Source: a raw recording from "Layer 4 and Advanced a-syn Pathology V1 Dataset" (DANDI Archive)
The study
Alpha-synuclein preformed fibrils, which seed Lewy-like aggregates, were injected into mouse primary visual cortex (V1), and neuronal calcium was imaged there in vivo: layer 4 at 3-6 months after injection, and another mouse line at an advanced stage.

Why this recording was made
It is one of many runs, spontaneous or with visual stimulation, collected to follow neuronal activity after injection. This is a live Scnn1a-Cre:GCaMP8s mouse at 6 months; the file does not say whether it received fibrils or was a control. The run is labelled DG, read as drifting gratings; stimulus times are not stored. Two-photon GCaMP8s, mainly in layer 4 excitatory neurons, brightens when they fire; it does not label aggregates. Left: fluorescence, fixed contrast. Right: same field, dF/F over each pixel's 30th percentile in the clip, 0% black to +84% white; fine speckle is noise, embossed edges are tissue motion. Raw rate 10 Hz, 4 frames averaged, so 0.4 s per movie frame; 150 frames, 0-59.6 s, an excerpt (raw frames 638-1237 of 1500). Rigidly aligned and smoothed; bleaching not corrected. Scale not recorded; the picture may be rotated or mirrored.

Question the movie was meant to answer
Which cells in this field change in calcium signal during the run, when, how strongly, and are they active together or separately?

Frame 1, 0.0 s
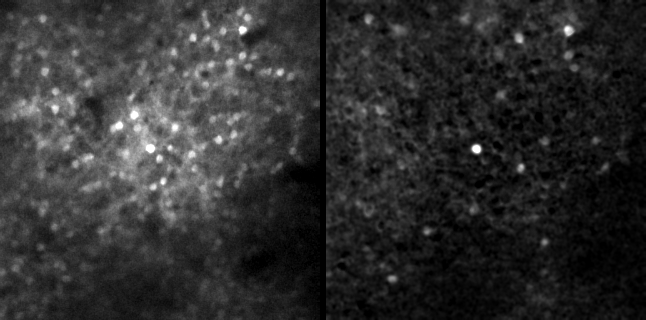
The tissue is layer 4 of mouse V1, where Scnn1a-Cre puts GCaMP8s mainly into the excitatory neurons that, in healthy cortex, receive thalamic visual input and pass it to the upper layers. When one of these cells spikes, calcium enters through voltage-gated channels and the sensor brightens, then fades over some hundreds of milliseconds to seconds as calcium is cleared, so each 0.4 s frame reports recent firing but not single spikes. Drifting gratings normally drive subsets of cells tuned to a given orientation, and the run asks whether such responses persist months after possible fibril seeding. Neither the aggregates nor this mouse's treatment can be read from the signal.

At this moment strong somatic activity is sparse. Many small, round somata are visible in a hazy neuropil, and the dark gaps are probably blood vessels or their shadows. Only one neuron, in the middle of the labelled cluster, is at the top of the dF/F range, at or above +84% over its own baseline; one near the edge of the field is close behind at about +80%, and perhaps a dozen scattered cells are mildly raised. Several cells bright in raw fluorescence show little dF/F, so their brightness probably reflects sensor level or resting calcium. The neuropil is not at its resting level: it sits about 14% above baseline across the field, which suggests moderate ongoing activity in the many fine processes.

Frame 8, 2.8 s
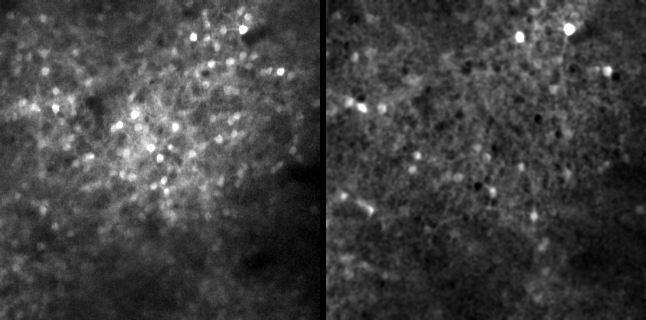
Strong activity shifts from one central neuron to a scattered set of cells, and by the end the surrounding neuropil has joined in. The central neuron stays at or near the dF/F ceiling for about 1.2 s, then falls to roughly 55% at 1.6 s and 40-50% at 2.4-2.8 s, as expected if its firing slowed and calcium was then cleared; some of the drop at 1.6 s is motion blur.

Two neurons near the edge of the field beside the dark vessel-like gap, both already raised at the start, dip to about 40% at 1.2 s, recover from 1.6 s and reach the ceiling by 2.8 s. Separate cells on both flanks also brighten in raw fluorescence, some to the ceiling, so they were probably recruited, although the dark edges beside some show that motion distorts their size. The neuropil, moderately raised until now, jumps from about 14% to 26% only at 2.8 s, suggesting shared input to many dendrites and axons while most somata stay unsaturated. A grating onset could explain this; so could arousal, since the tissue shifted at 1.6 s, but neither is recorded.

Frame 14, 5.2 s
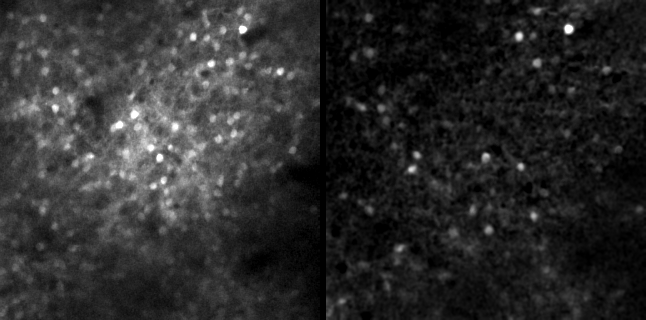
The shared activation holds in two waves and then subsides, while a few neurons keep their own timing. Neuropil dF/F is near 27% at 3.2 s, sinks to 17% by 4.0 s, returns fully to about 28% at 4.4 s, is still 23% at 4.8 s, then halves to 11% at 5.2 s. The fall probably reflects less synchronous input and calcium clearance in many fine processes. The 4.4 s frame shows tissue motion, but the signal stays high at 4.8 s, so the second wave was probably real.

Somata do not simply follow this background. The neuron beside the vessel-like gap stays at the dF/F ceiling throughout, suggesting sustained firing, and its neighbour holds the ceiling through 4.8 s before starting to dim at 5.2 s. A cell on the lower flank climbs to the ceiling by 3.2 s and stays near it through 4.8 s. The flank cells recruited earlier fade over 1-2 s, and others flare only briefly around 3.2-3.6 s. A close pair and another cell in the central cluster remain raised at 5.2 s as the neuropil falls, so local calcium in those cells outlasts the shared signal. Different tuning to an ongoing grating could produce this, but so could spontaneous activity.

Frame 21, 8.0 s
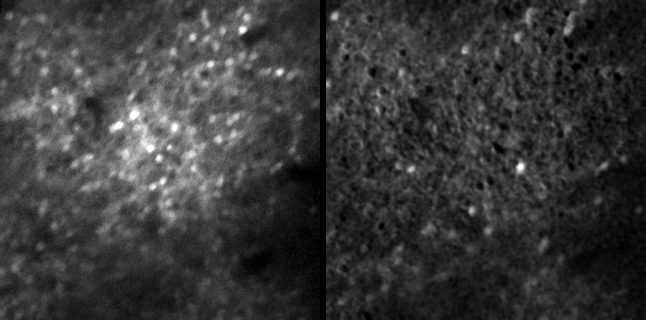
The local network falls nearly silent, and then several neurons re-engage almost together. Neuropil dF/F reaches baseline by 5.6 s and about 5% below it at 6.0 s, so the earlier drop was not yet the floor. The tissue is sharp through this fall, which favours real calcium clearance as shared input lapses. Somata dim too but stay visible, probably because their calcium clears more slowly or they fire a little.

At 6.4 s one cell of the close pair, a central-cluster neuron and the neighbour of the gap neuron all brighten, as neuropil creeps back to about 6-11%, so a modest common drive is likely. The other cell of the pair stays low, so even adjacent neurons are not locked together. The central-cluster neuron is strong by 6.8 s and near the ceiling at 8.0 s, suggesting renewed firing. The long-active neuron beside the vessel-like gap weakens from about 7.2 s, ending its sustained bout.

At 8.0 s the neuropil doubles to about 21%, but somata blur and many turn dark in dF/F, so a tissue or focus shift probably contributes to both; arousal or movement is possible.

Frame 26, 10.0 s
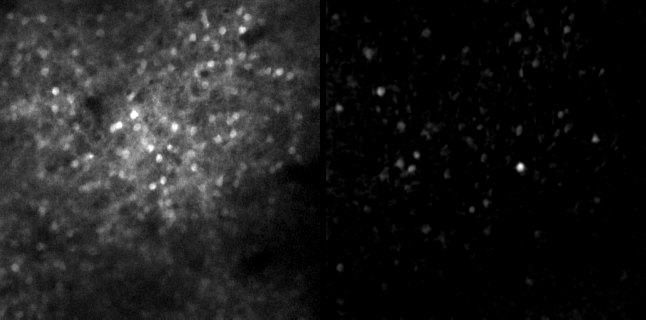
A second population-wide activation rises and collapses within about 2 s, while individual neurons keep their own timing. Neuropil dF/F climbs further to a broad peak of about 25% at 8.4 s, weakens through 9.2-9.6 s and is at or below baseline nearly everywhere by 10.0 s. Because the rise outlasts the blur at 8.0 s, that frame probably caught the start of real shared input, not only motion. It peaks about 4 s after the previous peak at 4.4 s; repeated gratings could produce this, but so could spontaneous or arousal-linked events.

The central-cluster neuron holds the dF/F ceiling through the neuropil's rise and fall, probably by continued firing. Two cells toward the upper edge of the cluster flare at 8.4 s and dim by 8.8 s. One of a small group on the cluster's flank peaks at 8.8-9.2 s, then fades, and a cell farther out brightens only at 9.6 s, as shared input wanes. This staggering suggests separate drive or tuning on top of the common signal.

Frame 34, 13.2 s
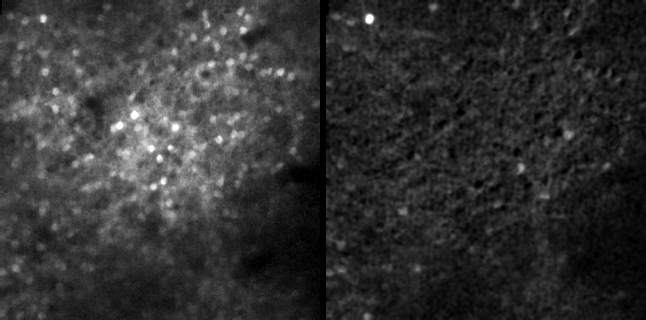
The network drops into its quietest state so far, then one distant neuron starts a strong bout before shared activity returns. At 10.4-10.8 s neuropil dF/F is about 9% below its usual baseline, yet the central-cluster neuron is still strong. It dims to about 55% by 11.2 s and 30% by 12.0 s, so its bout outlasted the shared event by about a second before its firing probably slowed; by 13.2 s it is brightening again.

A neuron at the far corner of the field, outside the dense cluster, brightens from 11.2 s, saturates by 12.0 s and stays there, suggesting sustained firing. A cell at the opposite edge of the field rises with it, more modestly, to 30-50%. A nearby cell is raised only briefly, around 11.6-12.0 s.

Neuropil returns unevenly, mainly on the corner neuron's side at 11.6-12.0 s, then across the field by 12.8 s, reaching about 16% at 13.2 s. Embossed edges and darkened somata at 12.8 s show a tissue shift, but soma sharpness is good at 13.2 s, so much of this third rise is probably real. Its peak comes about 4.8 s after the second, a loose repetition that neither establishes nor excludes grating drive.

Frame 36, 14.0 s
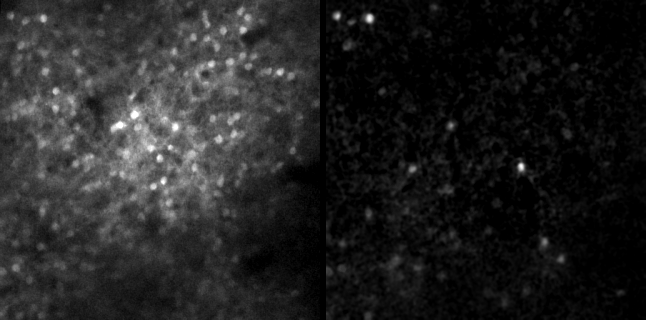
The shared activation drains away while a small, scattered set of neurons becomes more active. Neuropil dF/F is still slightly raised at 13.6 s, mostly on one side of the field, and by 14.0 s it is near baseline almost everywhere. Because some of it persists after the embossed edges have largely gone, the third rise was probably not motion alone, though it was brief.

The corner neuron is at the dF/F ceiling at 13.6 s and just below it at 14.0 s, about 2 s after it first saturated, suggesting continued but slowing firing. A neighbour nearer the corner joins at 13.6 s and is strong by 14.0 s. The central-cluster neuron that had led the previous bout re-engages, climbing from about 50% at 13.2 s to 75%, with a faint thin process, probably a dendrite, running from its soma. Two cells on the opposite side and a pair near the dim region rise more modestly. These neurons brighten as the neuropil falls, so common background cannot explain their gain; selective input or spontaneous firing could.

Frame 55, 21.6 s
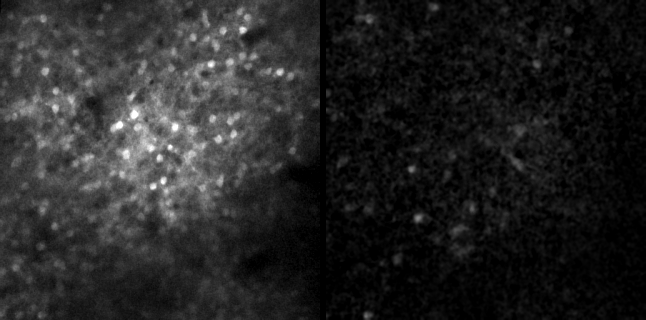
The network moves from a few strong bouts to weaker, more dispersed activity broken by two brief shared rises, with no neuron at the dF/F ceiling by the end. The two corner neurons have faded by 15.2 s, suggesting that their firing stopped or slowed. The central-cluster neuron declines later and unevenly: it is still strong at 15.2 s, rebounds to about 73% at 16.8 s and is faint by 18.8 s, so the bouts did not end together. A cell on the opposite side stays modestly raised for most of the interval, perhaps through low-rate firing.

At 16.8 s neuropil jumps across the field to about 16% while the somata are sharp, so this was probably real shared input, gone by 17.6 s. After a low of about -7% at 18.4 s, it climbs again from 20.4 s to about 14% at 21.2 s and halves by 21.6 s. One cluster neuron peaks at 20.4 s and fades before that peak, while a cell lower on the flank, up since 19.2 s, stays raised.

Diffuse patches below the cluster may be local neuropil or out-of-focus somata. At 21.6 s a thin process brightens leading to the now-quiet central-cluster neuron, possibly one of its dendrites, though a focus shift could also reveal it.

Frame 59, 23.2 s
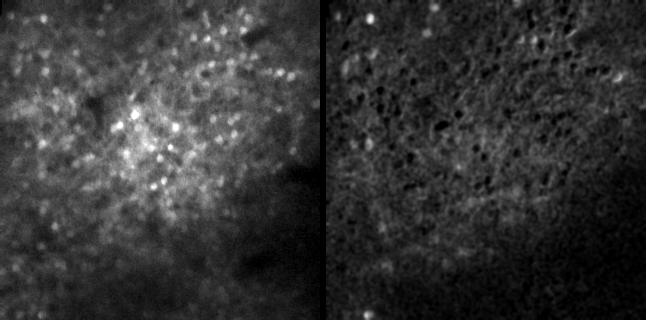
The network reaches another near-silent low, then shifts abruptly into a field-wide rise that coincides with tissue movement. Neuropil dF/F sinks by 22.4 s to near or below baseline almost everywhere. The thin process seen at 21.6 s is fainter at 22.0 s and gone by 22.4 s, so it was brief, whether calcium or focus. The two raised flank cells fade as well, while one cluster neuron keeps a modest signal at 22.0-22.4 s, probably from a little independent firing.

By 22.8 s neuropil brightens within one frame, to about 12%, and reaches 18% at 23.2 s. Many somata turn dark in dF/F and some dim in raw fluorescence, so a focus shift probably mixes with shared input; mass silencing of somata is unlikely. Two neurons near one corner are strong at 22.8 s; one, already slightly raised, stays strong while the other fades, suggesting separate firing. The cell at the opposite edge of the field, which had risen with the first of these at 11-13 s, rises with it again to about 50-60%. The event begins only about 1.6 s after the previous weak rise peaked, so shared events are not evenly spaced. Movement-linked arousal could explain the pairing with motion, but is unrecorded.

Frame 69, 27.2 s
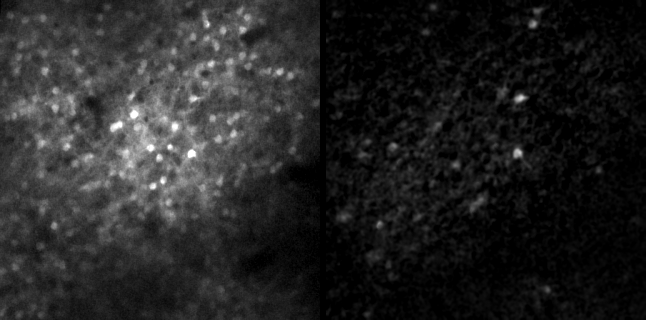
The shared activation becomes the longest strong one so far, and different neurons peak at different times within it before it collapses. Neuropil dF/F stays at about 16-25% from 23.2 s through 26.4 s, peaks at 25.6 s, then falls to about 5% by 27.2 s. Somata are strongly darkened at 24.4 and 25.6 s, so focus shift contributes there. The signal persists at 25.2 and 26.0 s with far fewer dark somata, strengthening the case for real, sustained input, whether from a grating, arousal or both.

One neuron in the central cluster and another lower on its flank rise together, are strong at 24.0-24.4 s and then fade gradually, the lower one joined briefly by a neighbour at 26.0 s. A different flank cell peaks at 25.2 s. The corner neuron weakens from 24.4 s, whereas the opposite-edge cell holds 55-75% until about 26 s. Two cells on the cluster's flank emerge at 26.4 s; one stays strong and the other climbs further by 27.2 s, despite the neuropil's fall. Their late activity points to separate drive, probably continued firing, rather than neuropil contamination.

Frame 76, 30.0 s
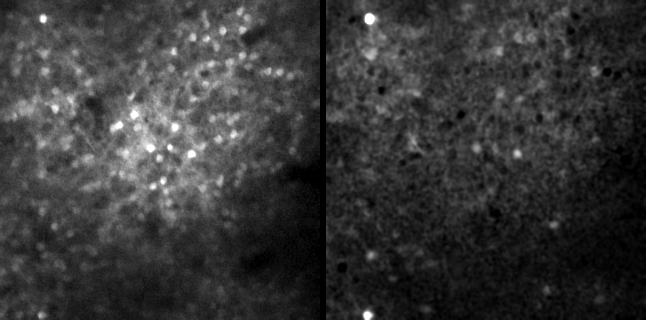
Within one renewed shared activation, one small group of neurons hands over to another. Neuropil dF/F sinks to about baseline by 28.0 s, while the two late flank cells stay strong, supporting separate firing in them. A neighbour of the upper flank cell lights up at 28.4 s, before the neuropil, and by 28.8 s the neuropil has risen and a central-cluster neuron is near the ceiling too. That neighbour briefly shows a thin process, probably a dendrite, although a focus shift could have revealed it.

This group fades over 29.6-30.0 s, the lower flank cell least, even as neuropil rises further to about 20%. Two neurons at opposite field edges now take over: both are weak at 29.2 s and at the ceiling by 29.6 s. They are the corner neuron and its opposite-edge partner, which had also risen together at 11-13 s and 23-24 s. Distant cells could share tuning, since mouse V1 intermixes orientation preferences, or belong to one recurring ensemble; spontaneous firing fits too. Many somata look dark at 28.8 s, so motion probably contributes to that frame; the neuropil rise outlasts it in sharper frames.

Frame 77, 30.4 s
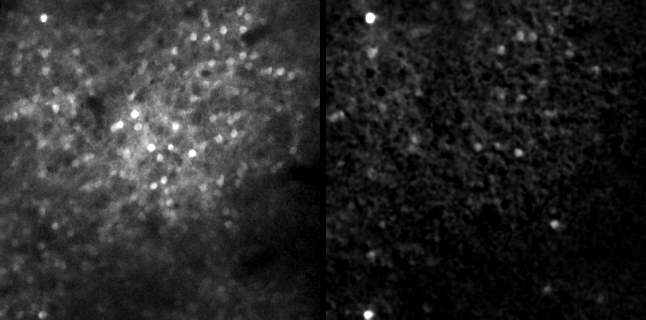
The shared activation collapses while the two distant edge neurons keep going. Neuropil dF/F falls from about 20% to 8% across nearly the whole field within one 0.4 s frame, yet both edge cells stay at the ceiling, so their calcium does not depend on the common signal and they are probably still firing. The lower flank cell also remains raised, and scattered upper-cluster cells stay moderately raised, standing out as the background falls rather than clearly gaining activity. A cell near the dim region does gain, from about 36% to 53%, against the falling neuropil, so it was probably newly recruited.

Lapsing shared input with calcium clearance is the likeliest cause of the fall, because the sharpness of the steady somata hardly changes between the two frames. A small tissue shift adds something: a streak on the cluster's flank at 30.0 s becomes compact and soma-like, and a few dark somata regain near-baseline signal.

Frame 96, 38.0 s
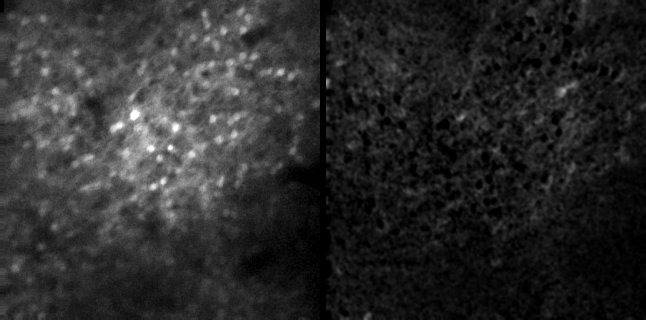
The two distant edge neurons end their bouts separately while the rest of the network quiets. Both are at or near the dF/F ceiling until about 34 s. The upper one weakens from 34.8 s and is faint by 37.6 s; the lower one is strong until 35.6 s and only then fades. They started together, but this unequal ending suggests related input at onset, with drive, adaptation or calcium clearance then differing between the cells.

The lower flank and central-cluster cells fade over 31.2-32.8 s, and one other cluster neuron brightens modestly around 34.4 s, then is gone by 35.6 s. Neuropil dips below baseline at 31.2 s, rises briefly to about 11% at 32.8 s, then is back at baseline by 35.2-35.6 s, when most somata are quiet too.

A weak neuropil rise of 6-10% appears at 36.0 s and lasts to 37.2 s, then lapses completely at 37.6 s. A new rise starts at 38.0 s, when blur and many dark somata point to added tissue or focus motion, so how much of it is shared input is uncertain. The elongated flank signal at 38.0 s could be an active cell with a process, or one brought into focus.

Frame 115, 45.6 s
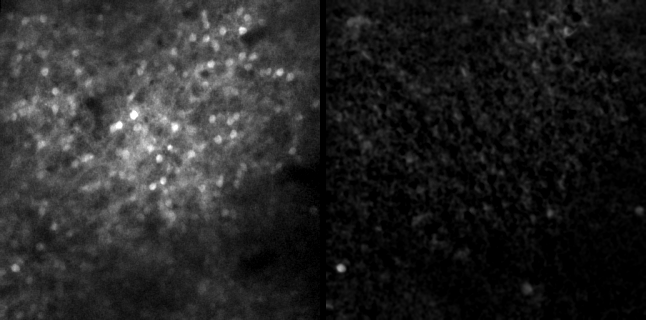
The renewed shared activation peaks at 38.8 s and then gives way to a deep, sustained quiet, while two neurons near different corners stay active. Neuropil dF/F climbs to about 21% at 38.8 s as the somata sharpen again, supporting real shared input, although dark somata still indicate some focus shift; it is back near baseline by 39.6 s. One cell of the cluster's close pair and one corner neuron are at the ceiling at 38.8-39.2 s; the cluster cell has largely faded by 40.4 s, just as the second corner neuron, already raised at 39.2-39.6 s, becomes strong. An elongated flank cell also flares at 40.4 s beside a weaker neighbour, with a thin process that is probably a dendrite. It is not the elongated signal seen at 38.0 s, which had already gone.

Neuropil then stays near or below baseline until 44.8 s apart from a small rise at 40.4 s, yet both corner cells remain bright at 41.6 s, so their calcium outlasts the common signal. The second is weak by 43.2 s; the first declines until 44.8 s, then brightens to about 50% at 45.2-45.6 s, suggesting renewed firing. Neuropil also returns weakly from 45.2 s, but mild blur leaves its source uncertain.

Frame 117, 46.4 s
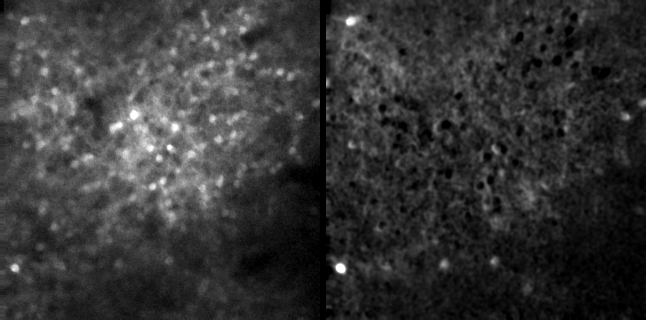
Shared activation strengthens abruptly, just after a burst of tissue movement, and two widely separated neurons are strongly active with it. At 46.0 s somata smear along one direction while neuropil dF/F holds at about 7%; by 46.4 s it has risen to about 19% across most of the field within one frame. A weak rise of 6-8% had already been present since 45.2 s, so some shared input may have preceded the smear.

Movement first and the large rise second would fit arousal or locomotion driving broad input, but many somata are now dark in dF/F, some with bright rims, so displacement and a focus shift contribute and mass silencing is unlikely.

The corner neuron that had brightened by 45.6 s survives the smear and reaches the ceiling, supporting renewed firing. The second corner neuron, which had followed it at 39-42 s, now goes from faint to the ceiling in one frame; firing is likely, though it could partly have moved into focus. Two cells below the cluster and one or two at the opposite edge rise modestly.

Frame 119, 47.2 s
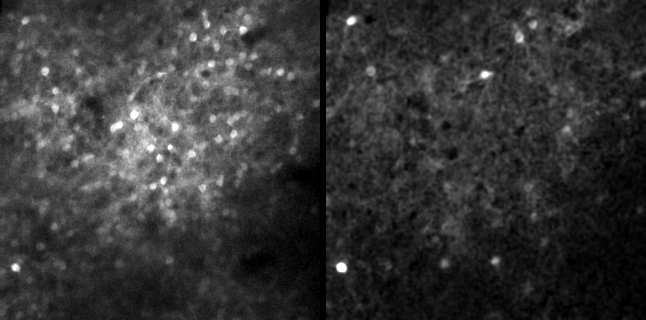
Shared activation continues as the tissue returns to focus, and new neurons stand out. Neuropil dF/F stays raised across most of the field while nearly all the dark somata return to near baseline by 47.2 s. Their quick recovery confirms that displacement, not silencing, darkened them, and the surviving neuropil signal supports real shared input, from a grating, arousal or both.

At 47.2 s an elongated flank neuron is suddenly at the dF/F ceiling, with thin processes that are probably dendrites. An upper-cluster cell is strong and ring-shaped, as expected when the sensor is largely excluded from the nucleus and the soma is cut near its middle. A third cell, on the opposite side, rises modestly. All three appear as focus sharpens, so their firing may have begun slightly earlier, unseen.

Both corner neurons remain bright through the focus change, supporting continued firing. Two flank cells brighten at 46.8 s and have mostly faded 0.4 s later, too briefly to separate firing from motion.

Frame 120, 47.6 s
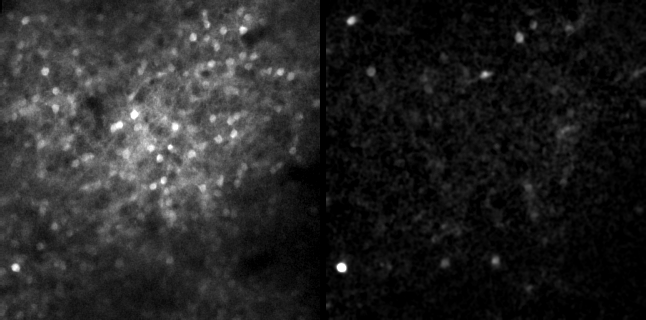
The shared activation collapses within one 0.4 s frame, about 1.2 s after it appeared, leaving a sparse set of active neurons. Neuropil dF/F drops to near or below baseline almost everywhere, probably because synchronous input to many fine processes lapsed and their calcium cleared. The tissue stays fairly sharp, but the last few dark somata vanish and the ring-shaped upper-cluster cell now looks compact, so a small focus change probably steepens the fall.

One corner neuron holds the dF/F ceiling and the other remains strong but slightly dimmer. The upper-cluster cell, the modestly raised cell and the two below the cluster also persist, so their signal is not just neuropil contamination. The elongated flank neuron falls from the ceiling and its thin processes nearly disappear, as expected if a brief burst ended and calcium cleared faster from dendrites than soma, though lost focus or the fading background could hide them too.

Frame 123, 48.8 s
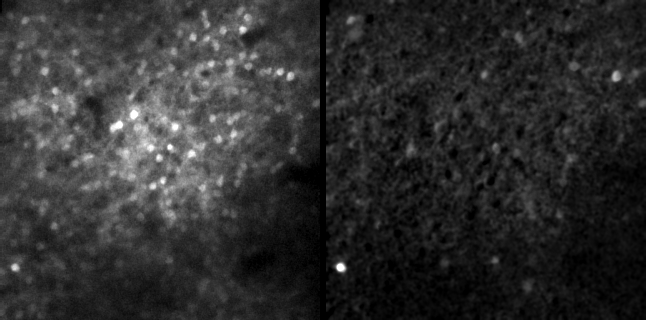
Shared activation reaches its floor and begins to return within about a second, while the set of active neurons turns over. Neuropil dF/F is back at baseline almost everywhere at 48.0 s, so the 47.6 s drop was not yet the low point. It then rises weakly at 48.4 s, mainly on one side, and across most of the field by 48.8 s, to about 14%. A few small dark somata appear in the cluster in that last frame, but overall soma sharpness is unchanged, so most of the rise is probably renewed input.

One corner neuron holds the ceiling throughout, probably still firing, while the other fades steadily to about half the range by 48.4 s. The elongated flank neuron declines from 47.6 to 48.4 s, which favours calcium clearance after a burst over abrupt loss of focus. The upper-cluster cell fades too. A neuron near the opposite edge emerges at 48.4 s and is strong by 48.8 s, brightening in raw fluorescence as well, so it was probably newly recruited. Two central-cluster cells rise only modestly, one before the neuropil returns.

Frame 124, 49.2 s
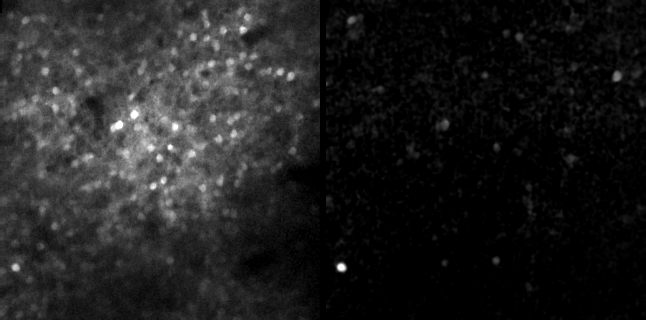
The brief return of shared activity ends within one 0.4 s frame, leaving a sparse set of neurons with their own signals. Neuropil dF/F falls from about 14% to baseline across most of the field. Soma sharpness barely changes across the fall, so lapsing input with fast calcium clearance in fine processes is the likelier cause, although the few small dark somata in the cluster disappear at the same time and a slight focus shift may add to it. The event lasted less than a second and was not the start of sustained shared activity.

The corner neuron stays at the dF/F ceiling, probably still firing. The recently recruited neuron near the opposite edge dims but remains clearly raised, consistent with slowing firing plus loss of the added background. One central-cluster cell keeps a modest signal, and the two cells below the cluster also persist. Another cluster cell changes from a crescent to a compact, slightly brighter soma, so refocusing could explain its apparent gain as well as new firing.

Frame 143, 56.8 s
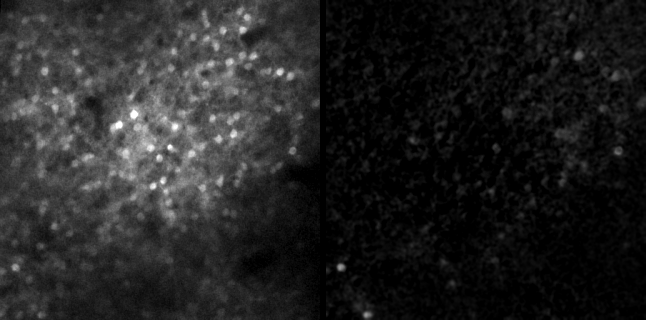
The network stays in a low, dispersed state, and the long-active corner neuron finally winds down. It remains at or near the dF/F ceiling through 50.4 s, fluctuates at about 55-75% until 54.8 s and is faint by 55.6 s, so it probably kept firing in weaker bouts well after the last clear shared event. The neuron near the opposite edge fades by 50.4 s, then brightens modestly again around 53.2-53.6 s.

Neuropil reaches lows at 50.4, 52.0 and, deepest, 55.2 s. The weak returns between them reach only about 5% and are patchy, on one side at 51.2-51.6 s and mainly around the opposite flank at 52.8-53.2 s, which favours local input over a population-wide event, though embossing at 54.4 s adds motion.

Other cells take short, separate turns: a lower flank cell is modestly raised over 50.4-55.6 s, another flares at 54.4 s, and one beside the vessel-like gap is up from 53.2 to 55.6 s. By 56.8 s neuropil rises weakly again, the corner neuron partly recovers, the edge cell nearby, last strong at 29-36 s, brightens from 56.4 s, and a ring-shaped cell stands out, suggesting modest renewed firing or refocusing.

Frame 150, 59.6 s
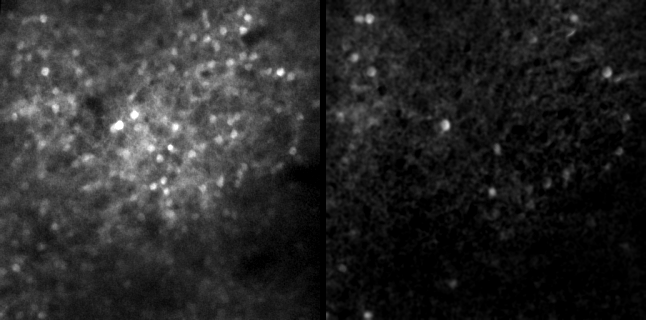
A final shared activation builds from one side of the field, and a new set of neurons joins it in sequence. The weak neuropil rise from 56.4 s spreads to about 11% at 57.2 s but is gone by 57.6 s, too brief to separate shared input from focus. At 58.0-58.4 s the neuron beside the vessel-like gap flares again with a thin process, probably a dendrite, while neuropil there is still at its floor, so it probably fired separately; it dims by 59.2 s.

Neuropil meanwhile rises on the opposite flank, strengthens by 58.8 s and becomes field-wide at 59.2 s, with few dark somata, then eases slightly at 59.6 s. This graded growth favours real, unevenly timed input over a focus jump. A central-cluster neuron climbs from faint to strong and stays so, a lower one peaks and dims, and an edge pair, including the corner neuron active at 12-14 and 30-34 s, stands out only at 59.6 s. The other corner neuron's recovery fades; its neighbour persists.

Over this excerpt, shared activation recurs at uneven intervals, mostly 3-5 s apart, with neurons active separately within and between events. Without stimulus times, grating responses cannot be assigned to individual events or told apart from spontaneous or arousal-linked firing.

